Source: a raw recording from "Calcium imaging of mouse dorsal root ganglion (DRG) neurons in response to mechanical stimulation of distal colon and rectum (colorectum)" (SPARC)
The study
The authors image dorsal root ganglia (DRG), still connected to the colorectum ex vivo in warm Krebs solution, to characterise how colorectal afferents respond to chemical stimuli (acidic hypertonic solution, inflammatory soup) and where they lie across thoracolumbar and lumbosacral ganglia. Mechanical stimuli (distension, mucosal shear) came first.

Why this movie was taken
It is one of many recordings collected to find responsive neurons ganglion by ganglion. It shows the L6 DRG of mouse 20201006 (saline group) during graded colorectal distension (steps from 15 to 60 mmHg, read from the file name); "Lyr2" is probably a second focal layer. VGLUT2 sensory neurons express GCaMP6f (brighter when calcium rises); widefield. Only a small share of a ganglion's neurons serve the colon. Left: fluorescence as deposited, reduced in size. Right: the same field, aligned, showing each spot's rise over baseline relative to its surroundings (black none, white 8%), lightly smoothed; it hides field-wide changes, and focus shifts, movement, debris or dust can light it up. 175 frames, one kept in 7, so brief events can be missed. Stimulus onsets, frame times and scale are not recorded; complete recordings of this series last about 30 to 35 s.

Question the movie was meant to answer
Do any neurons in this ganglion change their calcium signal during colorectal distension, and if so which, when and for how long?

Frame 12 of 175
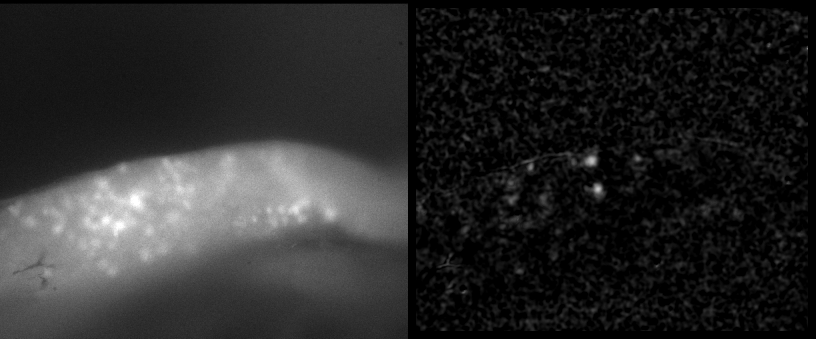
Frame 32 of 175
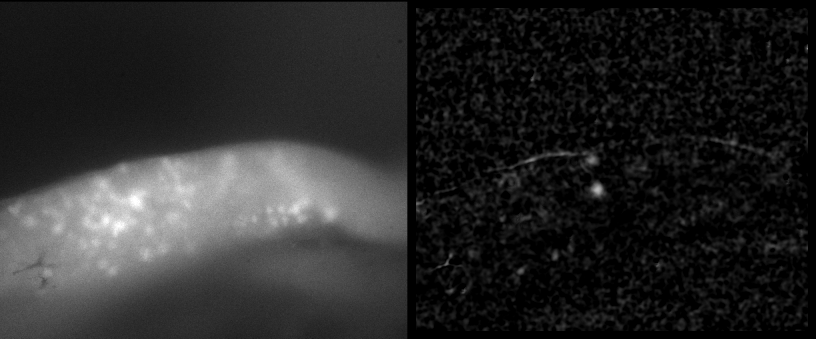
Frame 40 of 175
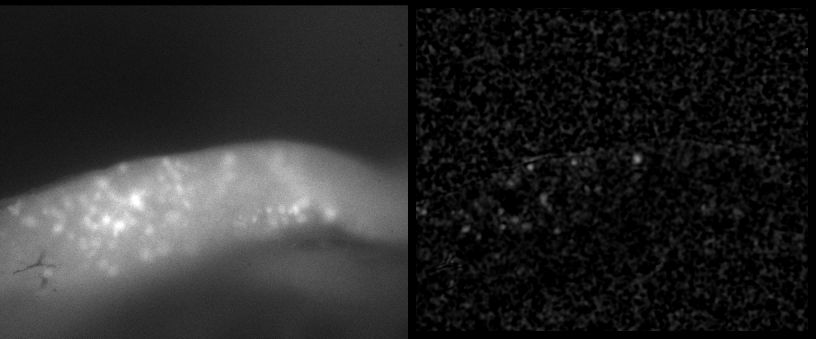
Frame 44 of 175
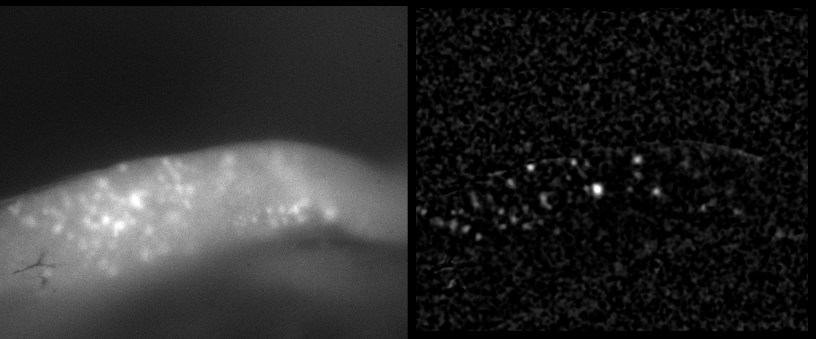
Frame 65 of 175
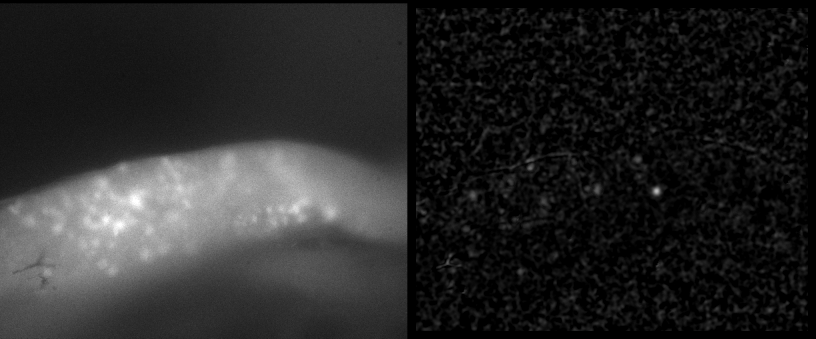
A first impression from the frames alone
One afferent fires through all four presumed pressure steps. Seen: the same soma brightens at about frames 9, 41, 74 and 105, holds for about 24 frames each time, then fades. It is absent from the map at frames 73, 135 and 145-175. Each onset and offset lies within about a frame or two of a ganglion shift. The climb continues after neighbouring shift-locked spots have levelled off (44, 76, 107), and a slow tail remains after they vanish (35, 99-100, 131). Known: sustained stretch responses are typical of slowly adapting, low-threshold pelvic afferents, and one soma among hundreds is a plausible yield for L6. Inference: this is the movie's best distension responder. Traction on the nerve could also drive it.

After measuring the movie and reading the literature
A gut-stretch neuron answers four pressure steps
In one recording, one nerve cell in a mouse spinal ganglion lights up during each of four presumed bowel-pressure steps and fades over seconds afterwards, as an ordinary low-threshold bowel stretch sensor is already known to do.

What cannot be tested comes first: there is no pressure trace, no calcium-insensitive channel and no nerve-cut or traction control, so what drives this cell is inferred. What is seen is that one neuron, 1 of 92 sites in this movie, rises in all four steps and then fades slowly.

The danger was a focus artefact. The ganglion jumps four times, by about 3, 6, 9 and 14 pixels, and resting cells sharpen at each jump; three other sites also rise in all four steps. This soma differs. It lags: one frame after a shift begins, 21 shift-locked spots are at a median 77-109% of plateau, the soma at 32-46%. It leaves a tail: 7.6% above its late level at frames 132-138, against a 97.5th percentile of 1.3% in 76 controls. Normalised to plateau the margin is narrower, 0.37 against a control maximum of 0.29. The strongest test is Lyr3, where the same soma, located from surrounding tissue, is invisible before distension, clear just after the last step and gone later, with neighbours unchanged: 12.9% against at most 0.57% in 66 controls. Saturation and the choice of ring do not explain the result.

Some measurements went against a simple reading. The cell does not fully recover between steps. In Lyr3 only the first two of four raw increments are clear (14.8, 11.6, 2.6, -1.5%), and in Lyr1 there is only a brief 4% rise near the first shift. The full pattern met the same rule in none of four other movies, although that rule assumes this movie's timing. So the four-step response is established in one recording, and that the cell responds is supported in a second.

Firing probably lasts through each step, because the signal decays within 10-14 frames once a step ends but holds for 24 during one. The published protocol, 5-second steps of 15, 30, 45 and 60 mmHg, fits the four shifts if a frame is about 0.2 s. Traction on the nerve rises with pressure and remains possible, at about 15%.

Biologically this is ordinary. The laboratory defined low-threshold muscular afferents as answering all four pressures, and the nearest paper opened, PMC6513768, put 34% of L6 colorectal afferents in that class and 18.4% in the muscular-mucosal class, which answers the same steps. Without a shear recording the two cannot be told apart. What remains is one more example cell, and a useful lesson in separating calcium from focus.

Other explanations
1. Focus or motion only: about 3%. For: edges are shift-locked, three focus components explain 82% of variance, and three other sites also rise in all four steps. Against: lag, tail, fit error 8.2 for focus alone against 1.7 with a slow component, and the Lyr3 post-step comparison.
2. Real calcium driven by traction on nerve or ganglion, or a non-colonic afferent: about 15%. For: movement and pressure cannot be separated here. Against, weakly: displacement grows about fourfold while the response does not; a saturating traction response would look the same. Low-threshold colorectal afferents are common in L6.
3. Spontaneous bouts: about 1%. Four of four bouts are step-locked here; two of four clearly in Lyr3.
4. High-threshold muscular class: unlikely, as it responds to the first and smallest shift here and in Lyr3.
5. Rapidly adapting afferent with a slow indicator: unlikely in this movie, as the plateau outlasts the measured decay; the brief Lyr1 response is a point in its favour.

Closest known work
Nearest: PMC6513768 (opened). Same laboratory, genotype, four-step 5-s protocol and L6 DRG: 34% of L6 colorectal afferents were LT-muscular and 18.4% muscular-mucosal, both responding to all four steps; its Figure 3B caption indicates examples. Differs: another animal; GCaMP6f returned to baseline in 1-2 s there, whereas decay tau here is about 2-3 s if a frame is 0.2 s. Left as new: only one more example cell.
PMC7991386 (opened): method paper, same class definition, 456 neurons.
PMC6288476 (opened by keyword): review; muscular afferents have low thresholds and wide dynamic range; this cell's calcium does not visibly grade.
PMC3791392 (not opened, seen): imaging of stretch-activated rectal afferent endings.

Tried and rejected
Translation registration of the left panel: residual shifts under 0.6 px, so it was already aligned; the shift was read from the black border instead. A kinetic script failed on syntax and was rerun as a check. 20200328 was first read with the wrong panel layout and redone. Focus regression was not trusted alone, as its components share the step timing. In the main movie adding focus to the slow model improves the error only from 1.91 to 1.68, so the focus share is poorly determined. Spot size: sigma 3.7-4.5 px in steps, 4.9-5.7 in gaps and tail, consistent with defocus outside steps. An earlier wording, that Lyr3 shows step-locked increments generally, was narrowed after a check.
Processing: the traces come from the raw left panel, not the smoothed, thresholded map, which did create the impression of full recovery. Keeping one frame in 7 cannot create 24-frame bouts, but it limits onset timing and can hide single spikes. Alignment and widefield focus do create shift-locked brightening in many sites; they do not explain the tail or the Lyr3 post-step image.

